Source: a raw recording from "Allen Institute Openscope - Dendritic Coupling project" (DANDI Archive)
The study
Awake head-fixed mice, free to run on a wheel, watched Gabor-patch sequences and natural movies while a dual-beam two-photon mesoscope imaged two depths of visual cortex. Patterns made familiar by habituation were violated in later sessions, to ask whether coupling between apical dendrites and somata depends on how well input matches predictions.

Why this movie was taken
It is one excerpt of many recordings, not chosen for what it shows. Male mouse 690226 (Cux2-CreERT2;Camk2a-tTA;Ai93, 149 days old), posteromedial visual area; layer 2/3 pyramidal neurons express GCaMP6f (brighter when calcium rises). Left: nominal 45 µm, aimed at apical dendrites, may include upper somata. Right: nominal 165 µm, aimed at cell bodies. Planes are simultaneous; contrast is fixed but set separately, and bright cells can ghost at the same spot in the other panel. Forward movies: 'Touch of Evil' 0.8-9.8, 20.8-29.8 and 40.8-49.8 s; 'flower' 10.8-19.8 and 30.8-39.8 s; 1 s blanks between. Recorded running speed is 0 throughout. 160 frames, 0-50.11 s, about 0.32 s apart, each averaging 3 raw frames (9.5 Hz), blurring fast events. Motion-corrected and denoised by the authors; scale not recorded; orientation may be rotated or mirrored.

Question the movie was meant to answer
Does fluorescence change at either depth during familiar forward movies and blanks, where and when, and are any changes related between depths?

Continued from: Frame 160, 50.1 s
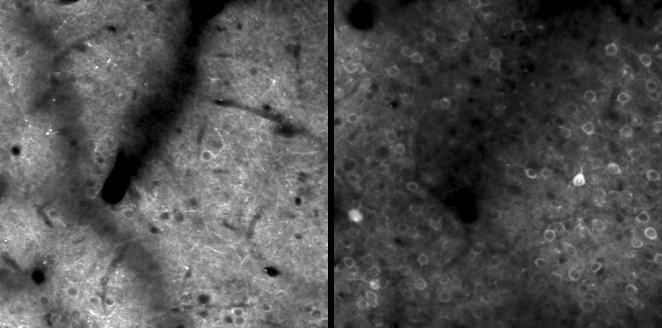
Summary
Layer 2/3 pyramidal cells combine inputs near the soma with inputs to apical dendrites near the surface. GCaMP6f reports calcium from spikes and from dendritic events, so joint brightening can suggest coupling. Here, both depths show sparse, shifting activity against a mostly steady population. Much of it returns when a clip is shown again: one deep soma peaks at 3.5, 23.3 and 43.2 s, and a forked shallow branch at 8.5, 28.0 and 48.5 s. Other cells follow their own schedule. The left-edge pyramidal cell fires repeatedly (0.6, 3.8, 9.8, 25.2, 37.8, 39.7-41.3 and 45.1 s); its basal dendrites usually fill and clear within about a second, while its soma stays bright for seconds. By 20.2 s that soma is dim, so its brightness partly tracks activity rather than expression alone. The cell beside the diving vessel probably fires at 0.6, 12.6, 17.0, 32.5, 36.2 and 39.4 s. The broadest recruitment runs from 39.1 to 40.7 s, across the end of a clip and a blank.

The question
Yes: fluorescence changes at both depths, during movies and blanks, in scattered cells and branches. Timing is partly set by the image. Activity patterns 20 or 40 s apart, when the same clip plays, resemble each other (mean correlation about 0.14 shallow, 0.09-0.13 deep), whereas different clips do not (0.03 or less). In another session from this mouse, two successive showings of one clip matched equally well, and its Gabor session showed no such 20 or 40 s repeat. Sparse, time-stable episodes are also reported for movies in V1 [PMC8397750]. Broad offset responses are absent, but one deep soma rises at 19.9, 29.9 and 40.0 s, as clips end.

Relations between depths are suggestive in two cells. The vessel-side soma, its deep neurites and an offset shallow process rise together repeatedly, although the process barely rose at 36.2 s. A blurred deep soma and its neurites rise with tortuous shallow segments at 11.7, 39.1 and 40.7 s. No continuous trunk is visible, ghosts explain some overlap, and shared input remains possible. The fork and soma that coincide at 48.5 s separate at other times. Nothing here tests predictability, because there are no violations.

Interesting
First, stimulus-locked and self-paced activity coexist. The T-shaped branch flares at 0.6, 10.7-11.7, 22.7 and 39.1 s, at different movie phases, and the tortuous segments at 11.7, 39.1 and 40.7 s but not at 31.5 s. They sometimes act together and sometimes alone, so they are probably separate arbors recruited by internal input. I am confident they recur, but not who owns the T-shaped branch. Sparse labelling with volumetric imaging could trace them.

Second, the left-edge soma holds its signal long after its dendrites clear. Slow calcium removal, a sensor-filled nucleus, continued firing or saturation could explain this. The difference is clear; its cause is not. Targeted electrical recording with a nuclear marker would separate these.

Third, the broad event at 39.1-40.7 s occurs without running, while earlier blanks stay quieter. An arousal shift is plausible, with low confidence from one event. Pupil and face video, many more repeats, and trials without movies could test it.

